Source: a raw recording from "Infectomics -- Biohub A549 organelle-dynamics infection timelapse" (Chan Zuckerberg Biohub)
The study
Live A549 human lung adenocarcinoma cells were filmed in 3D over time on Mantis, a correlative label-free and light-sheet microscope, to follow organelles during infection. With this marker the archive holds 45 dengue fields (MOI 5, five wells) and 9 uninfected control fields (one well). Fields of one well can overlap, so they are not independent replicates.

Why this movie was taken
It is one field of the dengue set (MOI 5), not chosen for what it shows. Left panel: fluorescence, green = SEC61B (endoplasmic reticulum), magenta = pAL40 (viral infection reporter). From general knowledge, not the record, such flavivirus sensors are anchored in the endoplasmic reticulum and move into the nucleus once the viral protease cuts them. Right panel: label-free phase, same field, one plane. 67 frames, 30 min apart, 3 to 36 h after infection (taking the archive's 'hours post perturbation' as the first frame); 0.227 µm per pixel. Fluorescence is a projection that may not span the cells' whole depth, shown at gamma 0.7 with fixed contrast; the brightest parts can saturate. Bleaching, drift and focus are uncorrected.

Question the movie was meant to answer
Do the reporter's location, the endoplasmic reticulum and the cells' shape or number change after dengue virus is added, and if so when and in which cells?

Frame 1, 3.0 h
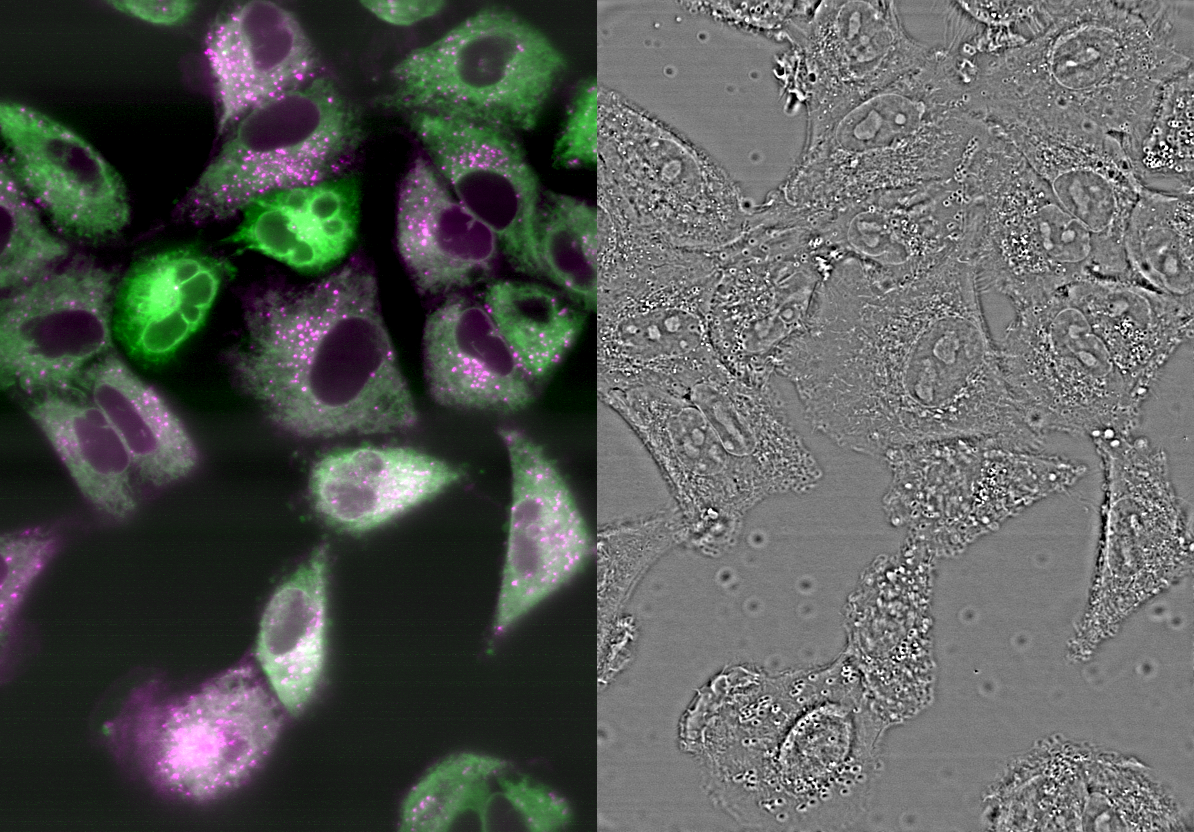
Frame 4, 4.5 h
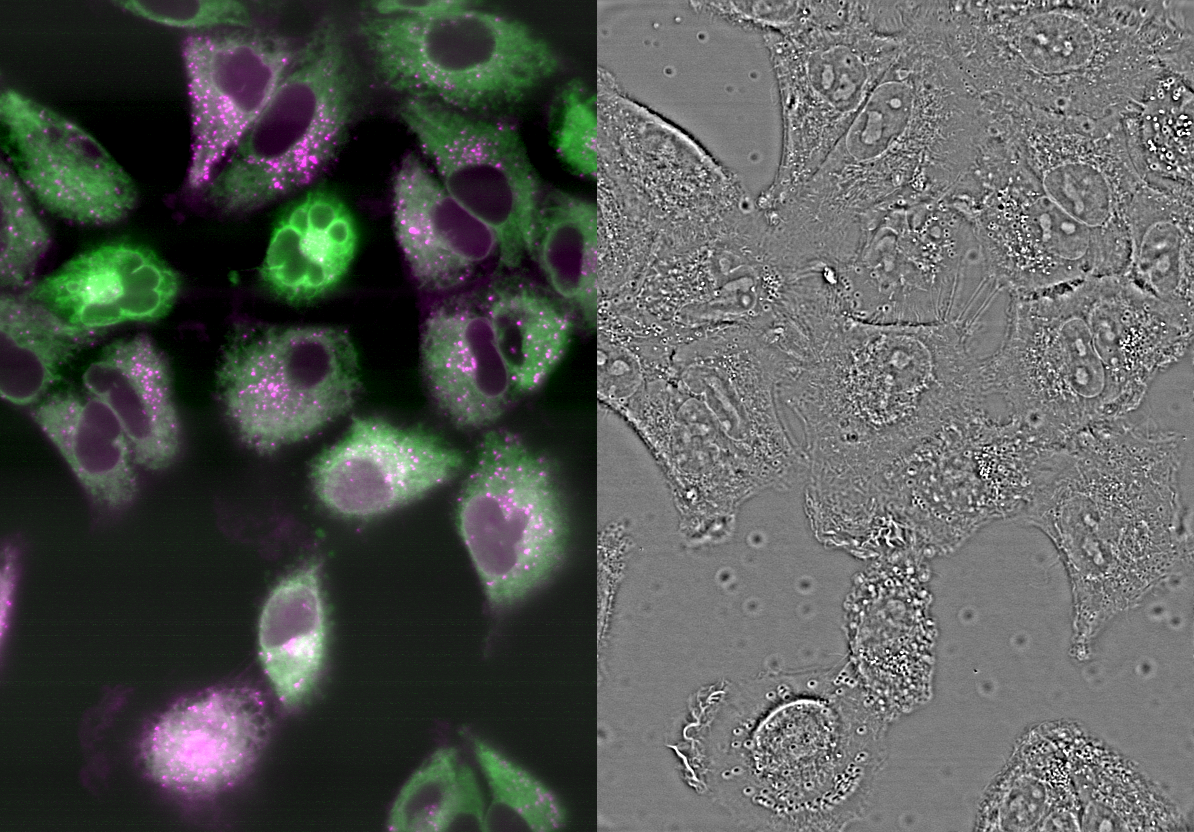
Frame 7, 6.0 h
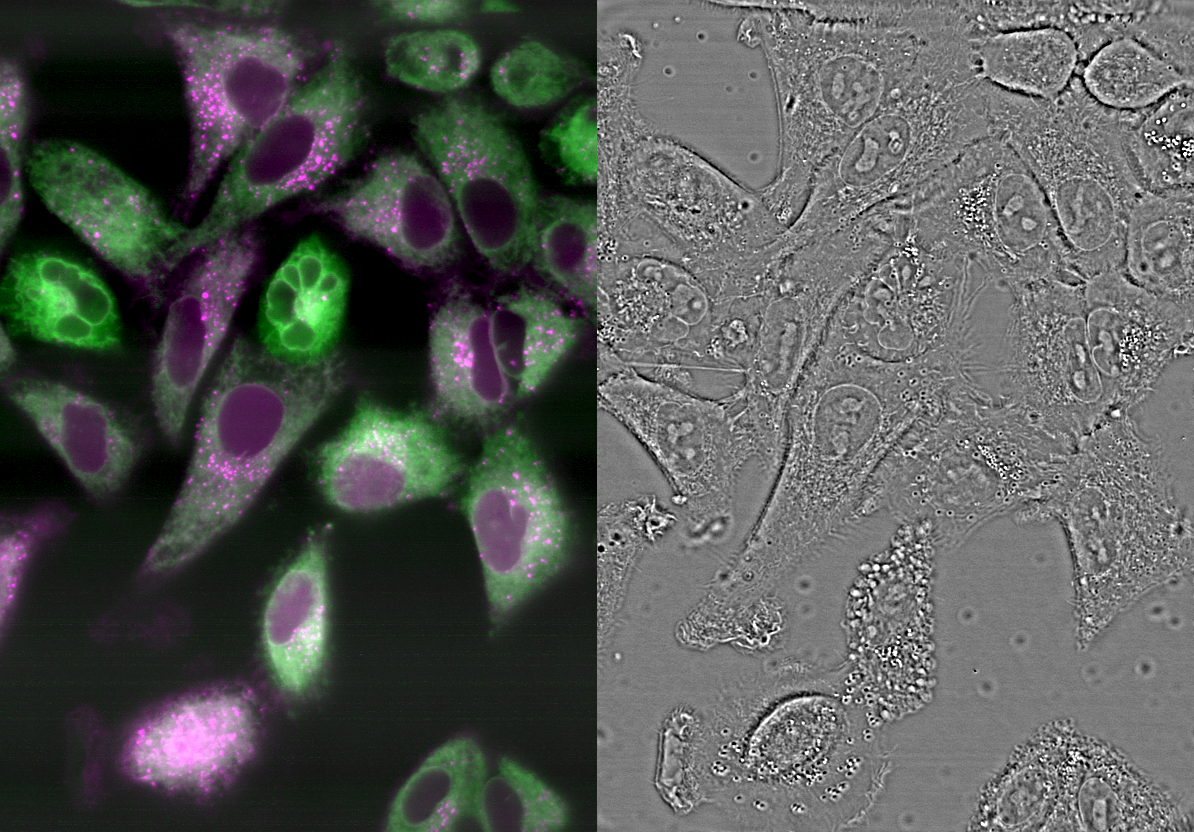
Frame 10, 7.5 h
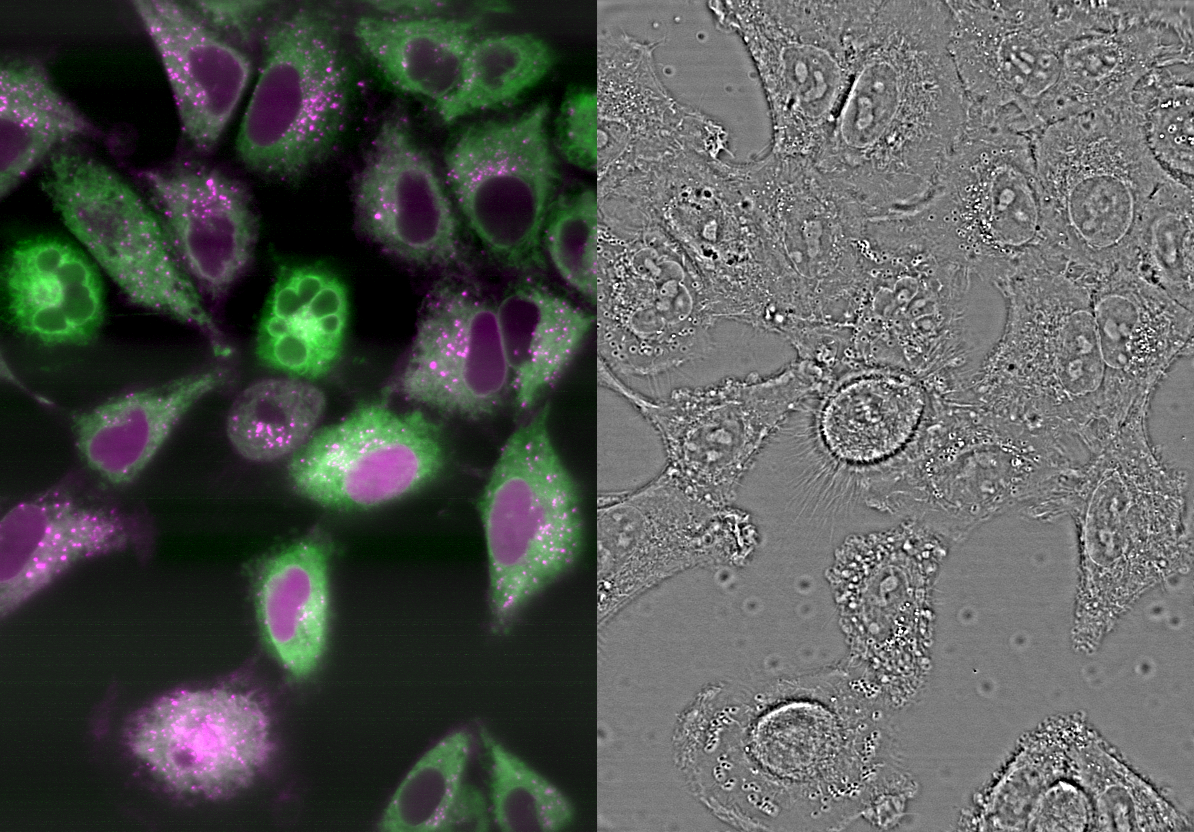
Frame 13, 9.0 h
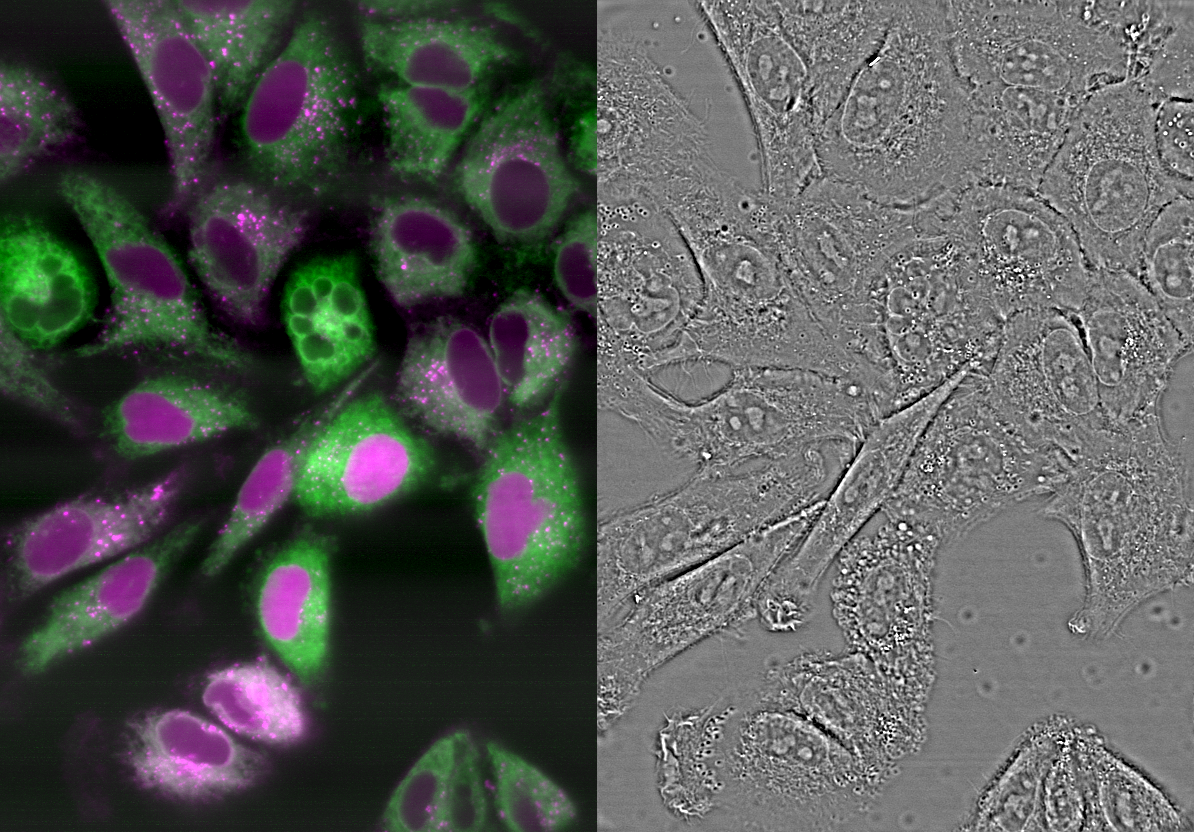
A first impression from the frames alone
Reporter puncta disappear hours after the nuclei fill. At 3-9 h most cells carry many bright reporter puncta that lack matching SEC61B, also through the central cell's mitosis at 7.5 h. They thin out after nuclear filling: the lower-left cell still has a cluster at 13.5-15 h beside a filled nucleus, few remain at 16.5-17 h, and almost none are visible anywhere by 19 h. The notes treat puncta only as a confounder at 3 h and never follow this loss. If the puncta are lysosomes or autophagosomes fed with ER-anchored reporter, cleavage would cut their supply and the lag would be their turnover time. A second route is possible: flavivirus NS2B-NS3 has been reported to cleave the ER-phagy receptor FAM134B, which could reduce delivery. Loss of puncta could then be a second, independent sign of protease action. Bleaching, or the fixed contrast, could also hide dim puncta.

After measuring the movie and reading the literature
Reporter spots outlast nuclear filling, then fade
Bright spots of the infection reporter in the cell body fade at similar rates in dengue and uninfected fields for about 15 hours, but in the second half of the films they go on to fade almost to nothing only in the dengue fields, hours after nuclei have lit up.

First, what went against the finding. Its key test, that spot loss follows each cell's own switch, came out null: in 17 cells with a seen switch the spots took anything from 0 to over 10 h to halve, and the extra slope after switching includes zero. Uninfected fields fade equally fast up to about 18 h (half-lives 5.6 and 8.9 h against 6.3-8.0 h), which meets the reader's own refutation for the window described. And the spots are not gone by 19 h: they are plain at higher gain, and the named lower-left cell keeps its spot number from 13.5 to 20.5 h while the brightest dim by more than half. Fixed contrast made dimming look like disappearance.

What stands is later. Between about 14.5-19.5 h and 26.5-36 h, spot signal fell below half in 40 of 44 tracked cells of four dengue fields, and in 2 of 20 control cells. Averaged over fields with an ER-texture correction, 3-17% remained in dengue against 52% and 102% in controls. One control was still declining slowly and one dengue field rose a little at the end. In the main movie 5 of 7 tracks halved and two rose.

Could the processing have made this? Saturation hides spots beside nuclei, so a border was left out. The projection may miss part of the cell depth, and a shift of spots out of it is possible, though all four dengue fields agree. Injected spots were recovered at least as well late as early. ER texture lifts the control level; a correction was applied, but in low-haze control areas the late plateau barely exceeds its null, so its height is uncertain. All controls come from one well.

The cause is untested. The ordinary reading is that cleavage empties the ER-anchored pool, cytoplasmic reporter falls about seven-fold or more, and slowly cleared spots are not refilled. Reduced synthesis in sick cells would look alike. That the spots are lysosomes is a guess; red proteins do persist there. NS2B3 cleavage of FAM134B is reported, but the same protease removes the cargo watched, so these films cannot show an ER-phagy block, and the spots are not an independent protease readout.

The nearest paper opened, FlavER, describes this reporter principle without a puncta passage; the dataset has no paper. What is left as new is small: residual spots outlast nuclear filling by hours and then run down only in dengue fields.

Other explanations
A) Bleaching, dilution by growth, or turnover of an initial load: fits the early phase, equal in controls. As sole cause of the late phase under 10%: controls keep 52% and 102% while dengue keeps 3-17%, and dengue nuclei lose about 21-25% from frame 31 to 61, though fresh reporter could mask nuclear bleaching.
b) Display contrast: explains the '19 h' disappearance; not the late loss, which survives linearising and spot injection (late recovery 0.86-0.98 at amplitude 40 and 0.91-1.00 at 80 in dengue fields, frames 49-67).
c) Less reporter synthesis or general decline of late infected cells: not excluded, about 20%.
d) FAM134B cleavage blocking ER-phagy delivery: about 5-7% as a detectable contributor; cannot be separated from loss of the cargo.
e) Cleavage of reporter inside the puncta, if these are ER-derived bodies, or altered lysosomal degradation: about 10%.
f) ER texture inflating the control plateau: partly tested. With channels swapped the excess is negative (-1.29, -1.72 in late controls), so the excess is red-specific, but this null is not independent of red spots. In low-haze control areas late positive and negative peaks are nearly equal (for example 5.10 and 5.17), so the plateau height is uncertain.

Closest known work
Nearest opened: PMC9640912 (FlavER; passages). Same: ER-anchored NLS reporter cleaved by DENV NS2B3, filmed live, nuclear signal from about 8 h, ER marker alongside. Differs: U2OS cells, GFP named in the plasmid construction; no passage matched puncta. Left as new: only the late run-down of residual puncta, with counts, and that the early fade is infection-independent.
PMC12336820 (passages): protease reporter; cites FAM134B cleavage; no puncta passage.
PMC13392929 and PMC13752564 (reviews; passages): both report Lennemann and Coyne 2017 (PMC5324851, not opened), NS2B3 cleaves FAM134B and suppresses ER-phagy; no live puncta time course in the passages read.
PMC3931630 (passages): mRFP and mCherry stay fluorescent in lysosomes; no virus. The pAL40 fluorophore is not given in the record.
PMC13485560 (abstract only): PRRSV lowers ER-phagy via FAM134B, mCherry-Sec61B assay; different virus.
PMC11203561 (opened): ER-to-nucleus PLpro sensor; no puncta match.

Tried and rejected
Tests the claim needs. (1) Alignment to each cell's switch: run, came out null (17 cells). (2) Uninfected comparison: run; goes against an infection effect before about 18 h, for it afterwards. Per-cell early comparison in controls could not be made (0 tracks spanned it). (3) Detection by spot injection: run; recovery is poorer in hazy frames, 0.40-0.89 at amplitude 40 in early dengue frames 1-13, so early counts are if anything low. (4) Texture null: run. (5) LAMP1, LC3, FAM134B label, bafilomycin, protease-dead sensor, second control well: cannot be run here. Rejected: complete loss by 19 h; low-threshold raw counts, dominated by ER texture in controls. The first script returned nothing and was replaced.

